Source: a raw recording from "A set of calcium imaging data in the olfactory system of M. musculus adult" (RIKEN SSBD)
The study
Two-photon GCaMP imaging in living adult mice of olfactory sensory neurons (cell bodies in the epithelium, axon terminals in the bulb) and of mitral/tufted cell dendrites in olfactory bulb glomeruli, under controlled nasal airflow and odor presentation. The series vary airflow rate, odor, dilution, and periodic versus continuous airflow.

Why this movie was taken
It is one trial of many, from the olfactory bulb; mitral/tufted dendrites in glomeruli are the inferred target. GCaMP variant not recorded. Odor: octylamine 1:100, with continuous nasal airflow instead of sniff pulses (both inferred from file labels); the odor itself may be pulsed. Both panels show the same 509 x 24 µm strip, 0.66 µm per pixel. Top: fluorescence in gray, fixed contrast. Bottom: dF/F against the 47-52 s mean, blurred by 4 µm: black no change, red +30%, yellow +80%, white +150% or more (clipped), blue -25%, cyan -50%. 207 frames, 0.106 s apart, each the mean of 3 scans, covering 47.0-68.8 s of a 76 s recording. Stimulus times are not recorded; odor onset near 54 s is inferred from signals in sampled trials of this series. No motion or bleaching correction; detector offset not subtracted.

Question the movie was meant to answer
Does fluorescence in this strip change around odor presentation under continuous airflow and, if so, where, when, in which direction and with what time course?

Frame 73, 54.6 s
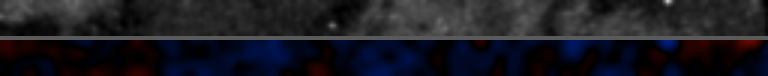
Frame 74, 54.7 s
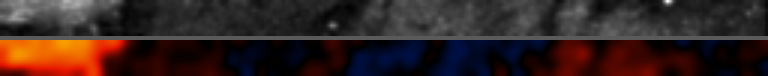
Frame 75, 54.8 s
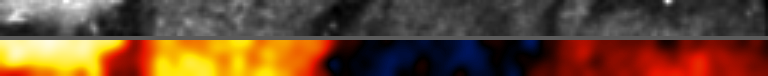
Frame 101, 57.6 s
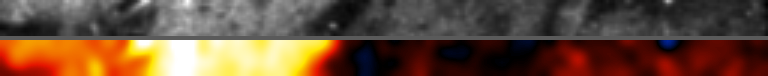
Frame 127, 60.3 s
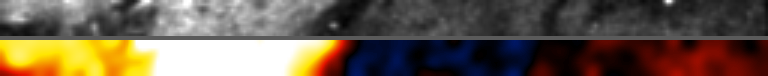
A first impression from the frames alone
Ten regular surges at about 1.7 Hz despite a continuous-airflow label, with abrupt start and stop. Seen (full-rate notes): surges every 0.6 s from the first cycle, none missed, shared by several domains, with no detectable train before 54.7 s or after 60.4 s. The contact sheets mostly sample this rhythm near its own period, so they hide it. Inference: pulsed odor, breathing acting on odor delivery, or a trial whose airflow was periodic for about 6 s. One untested reading joins this to the late plateau: flow pulses stop near 60.4 s while odor remains, so one glomerulus becomes steady and the other falls silent. A network oscillator is less likely because regularity is immediate and shared.

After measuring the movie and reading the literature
Ten odor-locked glomerular pulses, one every 0.6 second
In one trial, three of five measured patches of a mouse olfactory bulb brightened ten times at 0.6-second steps when the smell probably arrived and then stopped, more likely because a device pulsed the smell or the air than because the brain made the rhythm, although no device log was available to test this.

Mitral and tufted cells carry smell signals from glomeruli to the cortex. Their activity normally follows the sniff, partly because moving air excites the nose. Steady artificial airflow should remove that rhythm, so a strong rhythm in a trial labelled continuous airflow deserves a check. What cannot be tested comes first: there is no stimulus log, respiration trace or sister trial, so the cause is inferred from one recording.

The rhythm is real. Ten peaks appear in three of three named domains, with none missed. Of 32 small column bins, all 32 carry the rhythm; the 19 in phase with the edge each show ten peaks, and the other 13 run near antiphase. The first reader's 'shared' therefore needs narrowing. Peaks are 0.60 s apart with 13 to 15 ms scatter; rounded time labels allow 0.597 to 0.602 s. The train is full-sized and on the clock from its first peak, and no eleventh peak comes.

Three-scan averaging is unlikely to have made it: a faster rhythm folded down to 1.67 Hz would be cut to a quarter or less. A small image shift does follow the rhythm, but it could change brightness by less than 0.002 dF/F.

Some measurements go the other way. A 1.67 Hz residue of about 7% lasts in the far patch after the train, and 6 of 32 bins exceed their chance level. Before the train the quiet domain is borderline, and the test there is insensitive. The edge and dim domains are clean before onset down to 5% of train size. Dim-domain troughs are less regular near the end.

Regular spacing, immediate full size and a clean six-second block point to a machine (about 92% for some external pacing). I favour ten odor pulses through steady airflow, about 70%. That keeps the label correct and fits the record's warning that odor may be pulsed; in rats, steady clean flow gave no slow bulb rhythm. Pulsed airflow carrying steady odor is the main rival, about 20%, and the weak residue and borderline baseline slightly favour it. Breathing and an intrinsic oscillator are unlikely. The late plateau and edge undershoot are seen; whether odor remained is untested, as is whether antiphase reflects inhibition.

The source paper was not readable. The nearest paper I opened shows mouse mitral and tufted signals carrying odor dynamics in this frequency range. Nothing conceptual is left as new. The finding is sound but ordinary: most likely it shows the stimulus clock, and a valve or airflow log would settle it.

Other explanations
- Periodic airflow carrying steady odor, label wrong or switched: about 20%. For: the same kind of clock; weak residue after the train and borderline quiet-domain baseline. Against: edge and dim show nothing above 5% of train size before odor, though they may not be air-sensitive.
- Flow pulses stop near 60.4 s while odor remains (reader's link to the late plateau): about 2%, a subset of airflow pacing. Seen: dim stays at +4.1 to +4.5 while edge falls to -0.55 and recovers to +0.31. Untested: odor level. After-activity and rebound suppression are alternatives I did not test.
- Breathing: about 4%. Against: about 2% scatter and odor-locked start and stop; respiration was not recorded.
- Intrinsic oscillator released by odor: about 2%. Against: immediate full amplitude, no drift.
- Projection, averaging or excerpt artefact: under 1%. Each frame averages 3 scans. An alias would need a true 7.8 or 11.1 Hz signal, cut to 0.23 or 0.19 by averaging (1.67 Hz keeps 0.955), so true amplitude would be over 4 times larger; very unlikely with GCaMP, not strictly excluded. Column averaging cannot give antiphase domains. Excerpting hides times before 47.0 and after 68.8 s only. Motion is far too small.

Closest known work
Nearest opened paper: PMC8127944 (passages). Same: mouse M/T calcium signals carry odor-driven dynamics at 0 to 5 Hz; it also cites subthreshold M/T coupling to pulsed odor. Differs: natural plumes, wide-field imaging, sniffing mice. Left as new: nothing conceptual; only this trial's regular ten-cycle train with two opposed phase groups.
- PMC3027679 (opened, passages): continuous nasal flow gave no slow bulbar rhythm in rats; modulated flow did. Differs: rat, LFP and units.
- PMC3432043 (opened, passages): cites absence of slow patterning during continuous odor stimulation. Differs: freely breathing rats, intracellular.
- PMC6597857 (opened, passages): artificial inhalation gives inhalation-linked excitation and rare phasic suppression in M/T cells. Differs: inhalation-driven.
- PMC7378796 (opened, passages): sniff-locking is visible in GCaMP6f signals.
- Iwata et al. 2017 Neuron (no PMC id found, not opened): known only second-hand through PMC12506969 (opened, passages).

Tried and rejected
Motion, repeated frames, saturation and aliasing as causes. A strong hidden baseline rhythm: excluded above 5% of train size in edge and dim and 10% in far; not excluded in the quiet domain or inner right patch, where sensitivity is poor. A continuing full train: rejected, but a weak residue remains. A check failed on syntax and was rerun as a check. All ten searches were used without finding the source. PMC6596515 was not in the open collection; PMC7485133 had no match; PMC13330860, PMC9816207 and PMC12236928 gave no nearer case.

